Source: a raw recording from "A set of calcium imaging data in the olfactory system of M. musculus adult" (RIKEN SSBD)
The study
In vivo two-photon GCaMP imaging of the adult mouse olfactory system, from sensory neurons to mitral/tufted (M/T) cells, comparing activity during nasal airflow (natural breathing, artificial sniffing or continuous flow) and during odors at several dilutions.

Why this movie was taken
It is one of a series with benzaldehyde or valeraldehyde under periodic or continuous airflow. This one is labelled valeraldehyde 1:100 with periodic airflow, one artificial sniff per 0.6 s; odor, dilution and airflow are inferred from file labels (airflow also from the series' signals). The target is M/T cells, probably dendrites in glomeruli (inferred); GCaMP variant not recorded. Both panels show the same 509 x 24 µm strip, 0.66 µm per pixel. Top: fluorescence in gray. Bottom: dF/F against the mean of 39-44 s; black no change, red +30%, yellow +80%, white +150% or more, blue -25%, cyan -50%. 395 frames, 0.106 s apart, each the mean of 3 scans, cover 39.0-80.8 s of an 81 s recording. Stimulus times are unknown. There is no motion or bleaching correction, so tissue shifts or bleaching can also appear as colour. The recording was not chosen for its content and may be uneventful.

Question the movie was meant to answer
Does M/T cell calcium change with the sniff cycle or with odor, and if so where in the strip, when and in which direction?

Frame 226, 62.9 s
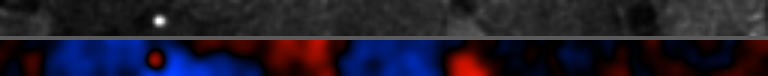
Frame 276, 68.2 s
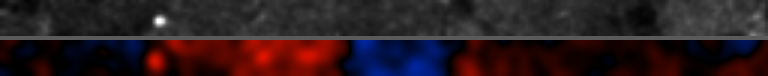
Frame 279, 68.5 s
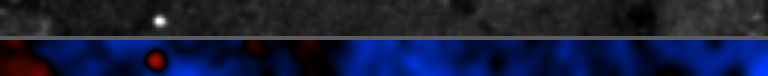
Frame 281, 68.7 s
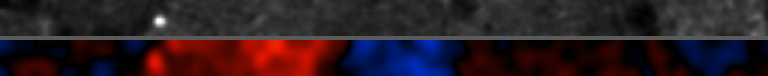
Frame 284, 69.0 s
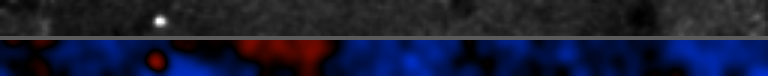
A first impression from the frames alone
Sniff response is lost after odor, then returns larger than before in the strongly driven group. Seen: after the probable odor offset the main group's sniff swing almost vanishes. It then grows cycle by cycle, with peaks from about +10% near 64 s to +24-26% at 67.0-70.5 s, about twice the pre-odor swing, while troughs return to 0-2% above the mean. Dendrites beyond the gap show no such growth. Simple recovery from adaptation should return to the earlier size. Inference: strong odor drive may leave a glomerulus-specific gain increase, for example facilitated transmitter release, fatigued local inhibition or residual low-level odor sensed at each sniff.

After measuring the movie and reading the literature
Sniff response overshoots after odor, cause unsettled
In one strip of a mouse olfactory bulb, the small calcium pulse that each puff of clean air evokes in the most odor-driven region nearly vanished after a strong odor and grew back over about six seconds to 1.5-1.7 times its former size in 2 of 2 recordings with that odor, but in neither recording with a second odor; lingering odor is the likeliest cause but could not be tested.

What could not be tested comes first. Separating residual odor from a real gain change needs an odor sensor at the nose, blank trials or sensory-axon imaging. The record has none. The one test possible here, response phase, was not decisive. The overshoot also failed to appear in 0 of 2 benzaldehyde sniff movies.

What is seen: clean air, one artificial sniff per 0.6 s, drives small calcium pulses in most mitral/tufted groups of this strip. Valeraldehyde drives one group far harder from 54.6 s to about 60.6 s. Its air-sniff swing then drops to 0.37 of the old value, passes 1 at about 65-66 s and plateaus until sniff locking stops at 72.7 s. Late/pre is 1.73 (CI 1.55-1.93) and, in the replicate, 1.49 (1.22-1.74), 2 of 2. Pre-odor windows vary only from 0.91 to 1.08. The far side of the group overshoots in both movies; the near side of the group only in one. Other groups recover to 0.3-1.0.

Could processing have made it? Frame averaging and blur are the same before and after odor. Gamma changes the ratio only to 1.64 and 1.42. Body swing falls and vessel swing is steady; a drift of about 0.7 µm remains. The mean rises 1.27 and 1.23-fold, so a nonlinear indicator could supply part of the growth, but 1.35 and 1.20 remain after dividing by it. The excerpt starts at 39 s, so earlier odor exposure in the recording is unknown.

What it means is inferred. At the far side the added part leads the air response and lags the strong-odor response, as weak odor would. With other references this lead shrinks to 7-28 ms in movie 78, and over the whole group it is absent. In 2 of 2 benzaldehyde sniff movies another group, briefly excited at onset and then hardly sniff-locked, develops a 13-fold sniff-locked response about six seconds after offset, nearly half a cycle from its air phase. That is not the air response amplified; residual odor acting on sensory cells leaving block, or a delayed rebound, would fit.

I favour residual odor plus recovery (50%), then gain change (20%) and disinhibition or rebound (20%). Growth followed by plateau speaks against simple clearance. The nearest paper opened, PMC13066794, has long post-odor activity but inverted relative to odor responses; PMC6597857 has incomplete clearance. The overshoot of the air-sniff response in the driven group, in one strip, was not found in print.

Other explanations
Gain increase on the airflow response (the reader's): about 20%. For: growth then plateau, whole-group phase equal to air phase, confined to the driven group, odor map. Against: 0 of 2 benzaldehyde movies, though their odor drive was weaker (swing about 11 against 28-31); no carry-over to the next recording (pre-odor swing 2.44 in 78, 2.35 in 79).
Release of lateral inhibition, OFF or rebound activity: about 20%. For: gap and left groups are still depressed (0.32-0.75), which could disinhibit the main group; inverted OFF responses are published (PMC13066794), and the benzaldehyde response fits them. Against: in valeraldehyde the overshoot is in the ON group; the 5-6 s delay is slow for simple rebound.
Raised calcium baseline with a nonlinear indicator: a contributor, unlikely alone, about 5%. The mean rises 1.27 and 1.23-fold while the swing rises 1.72 and 1.48-fold; dividing by the mean leaves 1.35 and 1.20. In benzaldehyde the mean rises 1.45 and 1.36-fold without overshoot.
Motion, focus, bleaching, display: about 5%. See full report.
Simple recovery without overshoot: fits the other groups, not the main group in valeraldehyde (CIs exclude 1).

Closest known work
Nearest opened: PMC13066794 (passages). Same: mouse M/T glomerular dendrites, two-photon, post-odor activity lasting seconds to a minute, rebound after suppression mentioned. Differs: awake mice, OFF patterns anticorrelated with ON, no artificial sniffs or sniff-cycle gain in the passages read. Left as new: the air-sniff swing overshooting in the ON group (2 of 2 valeraldehyde movies).
PMC6597857 (passages). Same: artificial inhalation, two-photon, post-odor transients ascribed to incomplete clearance. Differs: no gradual growth in the passages read.
PMC3578271 (passages): OFF responses, and rebound above baseline in 4 of 7 odor-inhibited juxtaglomerular neurons. Differs: cell type, not sniff-locked.
PMC4672005 (passages and abstract): adaptation and concentration act similarly on M/T responses. Differs: no post-odor overshoot in the passages read.
PMC5719977 (passages and abstract): mitral cell adaptation to background odor. Differs: no post-odor sniff overshoot in the passages read.
PMC10957668 (opened): no match for airflow terms.
Patterson et al. 2013, odor afterimage: cited by two of these, not opened.

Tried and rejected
Noise: rejected by pre-odor windows (0.91-1.08), no-flow swing and bootstrap. Motion: lateral body swing falls in both movies (0.23 to 0.09 px; 0.40 to 0.24 px) and vessel swing is unchanged (0.60, 0.62; 0.91, 0.85), but the body has shifted by about 1 px (0.7 µm), so a small focus change is not excluded. Gamma: without undoing it the ratios are 1.64 and 1.42. Saturation: at most 0.003% in the main ROI in movies 79 and 78. Stronger airflow: the right end falls. Phase test of air against odor: run with several references, not decisive. A profile regression and a texture check in a check were cut from the output and are not used.

